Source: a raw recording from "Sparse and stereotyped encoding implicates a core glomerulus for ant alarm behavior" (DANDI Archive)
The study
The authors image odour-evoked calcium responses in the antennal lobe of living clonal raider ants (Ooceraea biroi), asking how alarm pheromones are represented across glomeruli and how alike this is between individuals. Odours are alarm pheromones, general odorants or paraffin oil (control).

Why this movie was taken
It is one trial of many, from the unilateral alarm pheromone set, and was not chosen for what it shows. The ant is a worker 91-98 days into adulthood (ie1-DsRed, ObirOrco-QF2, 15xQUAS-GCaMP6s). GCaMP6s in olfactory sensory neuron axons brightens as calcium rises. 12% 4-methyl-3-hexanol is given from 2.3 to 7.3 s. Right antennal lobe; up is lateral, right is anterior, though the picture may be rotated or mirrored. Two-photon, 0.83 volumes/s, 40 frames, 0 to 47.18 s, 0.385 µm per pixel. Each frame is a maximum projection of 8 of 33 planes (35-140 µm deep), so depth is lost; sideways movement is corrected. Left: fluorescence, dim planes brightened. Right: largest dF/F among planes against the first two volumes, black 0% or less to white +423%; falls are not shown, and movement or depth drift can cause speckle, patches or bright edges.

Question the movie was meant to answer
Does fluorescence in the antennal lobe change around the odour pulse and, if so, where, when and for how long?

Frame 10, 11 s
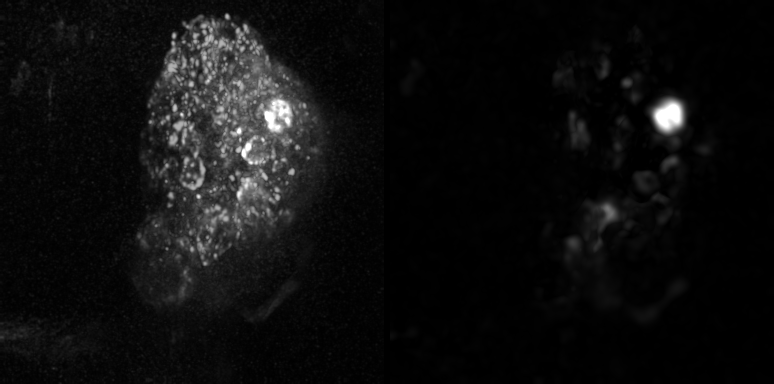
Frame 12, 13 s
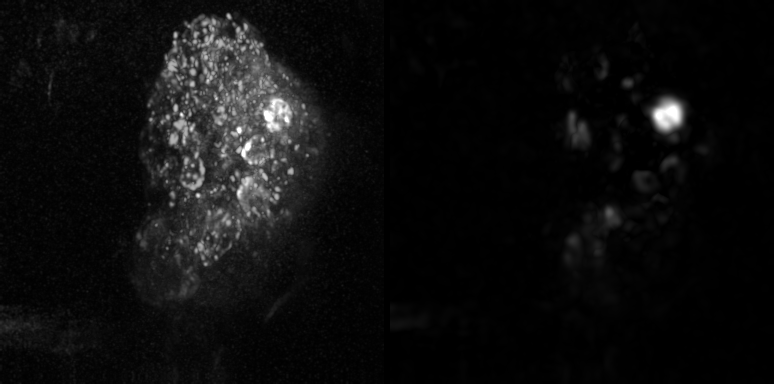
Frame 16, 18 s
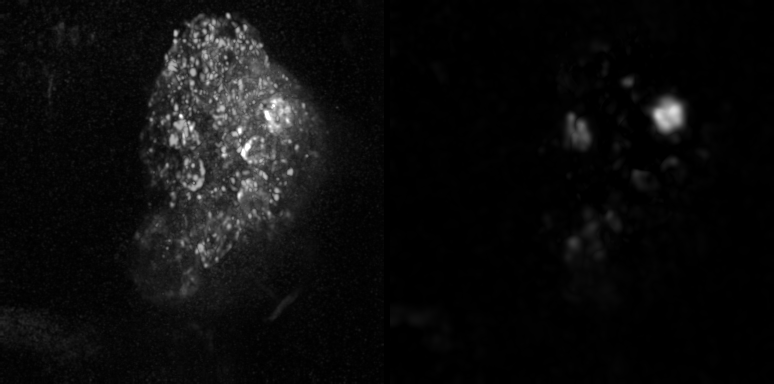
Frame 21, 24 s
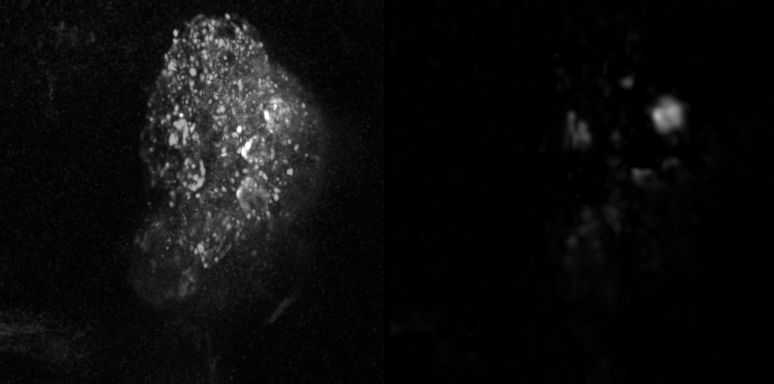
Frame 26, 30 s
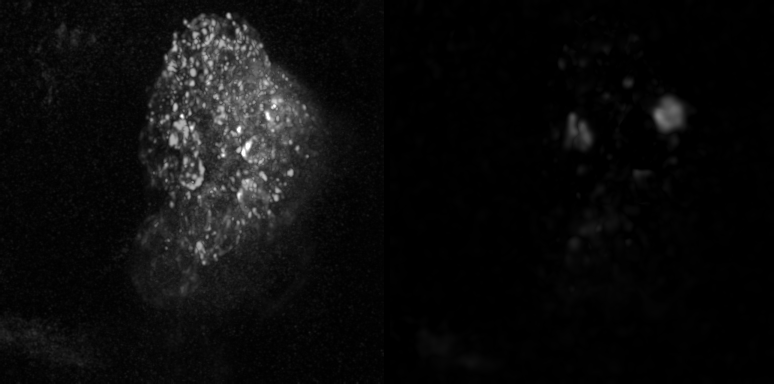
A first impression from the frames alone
Olfactory axons of the responding glomerulus keep calcium above rest for about 40 s after a 5 s alarm pheromone pulse. Seen: dF/F stays near the clipped maximum until about 12 s, reaches half its plateau at about 24-25 s and remains faintly above zero at 47 s, with a nearly constant outline. The decline continues through several lobe shifts and the 36 s jolt. Established: GCaMP6s decays over about a second, so the indicator cannot explain this. Inference: lingering pheromone, prolonged receptor firing, slow calcium clearance or presynaptic modulation could hold the input on. If neural, it would give the alarm signal a short memory at the first synapse.

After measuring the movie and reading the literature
Ant smell-nerve calcium fades slowly after alarm scent
After a nominal five-second puff of alarm scent, calcium in one cluster of an ant's smell-nerve endings faded over tens of seconds in three of four trials from three ants (the fourth was spoiled by drift), but lingering odour or slow calcium clearance could cause it.

The experiments that would show why the signal lingers could not be run: there is no odour trace at the antenna, no spike recording, and no general odorant movie. The cause is untested.

What is seen is narrower than the first reader wrote. One anterior-lateral glomerulus answers 4-methyl-3-hexanol strongly and its axonal calcium falls slowly: mean dF/F is clipped near 415% at 8.5-12 s, 213% at 24 s, 149% at 30 s and about 50% at the end, with tau 16.4 s. The raw panel gives a quicker fall, tau 12.5 s and half-fall at 21.8 s. Slow decay appears in 3 of 4 trials, from 2 of 3 ants; the fourth drifted. The same ant's repeat correlates at 0.993. Paraffin oil in that ant, 1 of 1, gave nothing comparable.

Persistence to 47 s is not secured. The raw signal is last above its pre-response scatter at frame 37 in the main movie, about 44 s, and at frame 31, about 36 s, in the repeat. It lasts to frame 40 in the second ant, whose late footprint is poor. On the right panel the site stays above the 95th percentile of lobe discs but below the 99th. The display takes the largest change among eight planes, hides falls, and has a two-volume baseline, so depth drift can add a small positive tail. It could produce part of the last seconds; it would not produce a localised, pulse-locked rise of over 400% that repeats and is missing with solvent. Original planes were not available to check.

The nominal pulse is a valve command. Visible onset is about 3.7 s later, and the same group's rig has a vial, manifold and 3 s delay, so odour may arrive late and leave slowly. In moths, sustained pheromone tails were traced mostly to tubing, though some activity remained with cleaner delivery. In fly receptor terminals a 5 s odour gives 40-90 s of calcium, shortened when intracellular stores are blocked. Either would look like this. Weaker glomeruli here have tau 10-16 s, too noisy to choose. I give about 80% to these ordinary causes together and 10% to a pheromone-specific neural trace.

The reader is right that the indicator alone is too fast (established knowledge). The memory idea is inference. The source paper was not open. A sibling paper's caption says time series that include the source's 90-day-old ants are plotted, for related odours. The nearest paper opened is PMC3226658; only the species and odour are left as new. It is a new case of a known kind, of low interest.

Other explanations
1. Persistent receptor firing specific to alarm pheromone (a short memory): about 10%. For: repeats in two ants; some moth activity outlasts the pulse even with low-adsorption delivery. Against: specificity untested, and the signal is near baseline by 36-44 s in both trials of the main ant on the raw panel.
2. Indicator kinetics alone: about 4%. GCaMP6s decays over about a second to a few seconds after trains (established knowledge), too fast for tau 9-17 s.
3. Drift, bleaching or display: about 4% for the main decay, but a real candidate for the last 5-10 s. Lobe correlation to the first frames falls to about 0.75 and brightness by about 6%. Against it for the main decay: ring near 5%, footprint kept, repeat r = 0.993, no response to solvent.
4. Presynaptic modulation: about 2%, no evidence here.

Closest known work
Nearest: PMC3226658 (opened, passages read): Drosophila receptor axon terminals, 5 s odour, calcium lasting about 67, 40 and 90 s for three odours, shortened by blocking calcium stores. Same: compartment, pulse length, time scale. Differs: fly, general odours, bioluminescent indicator. Left as new: only the species and the alarm odour.
PMC11449909 (opened, passages read): moth pheromone neurons; earlier sustained responses judged a tubing artefact, though some sustained activity remained. Differs: spikes, moth.
PMC5960692 (opened, passages read): fly receptor axons with on, off and prolonged types under measured near-rectangular pulses; most positive responses returned to baseline within the 20 s recording.
PMC11265976 (opened, passages read): same ant line and group; time series plotted, persistence not discussed in passages read.
PMC13733831 (opened, only about 2,000 characters, no match). PMC9941220 (not opened, seen in search).

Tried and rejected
Clipping as the cause of slowness: rejected, since it is gone by 15.7 s and later windows give tau 14-17 s. 
Drift as the cause of the main decay: rejected for the main movie and same-ant repeat; accepted as a confound for rec_15994113. 
Projection bias: tested by comparing the site with equal discs across the lobe; it does not explain the decay to about 36 s, as the site in frames 32-35 (88%) is well above the 95th percentile (34%) though below the 99th (106%), but it can explain part of the last seconds. 
A lasting plateau: free-offset fits gave negative offsets in the right panel of main (-30 +/- 16) and same-ant repeat (-22 +/- 9), against a plateau. 
Separating odour from calcium by comparing glomeruli: inconclusive. 
A memory lead on 'supersustained' larval responses was not found.

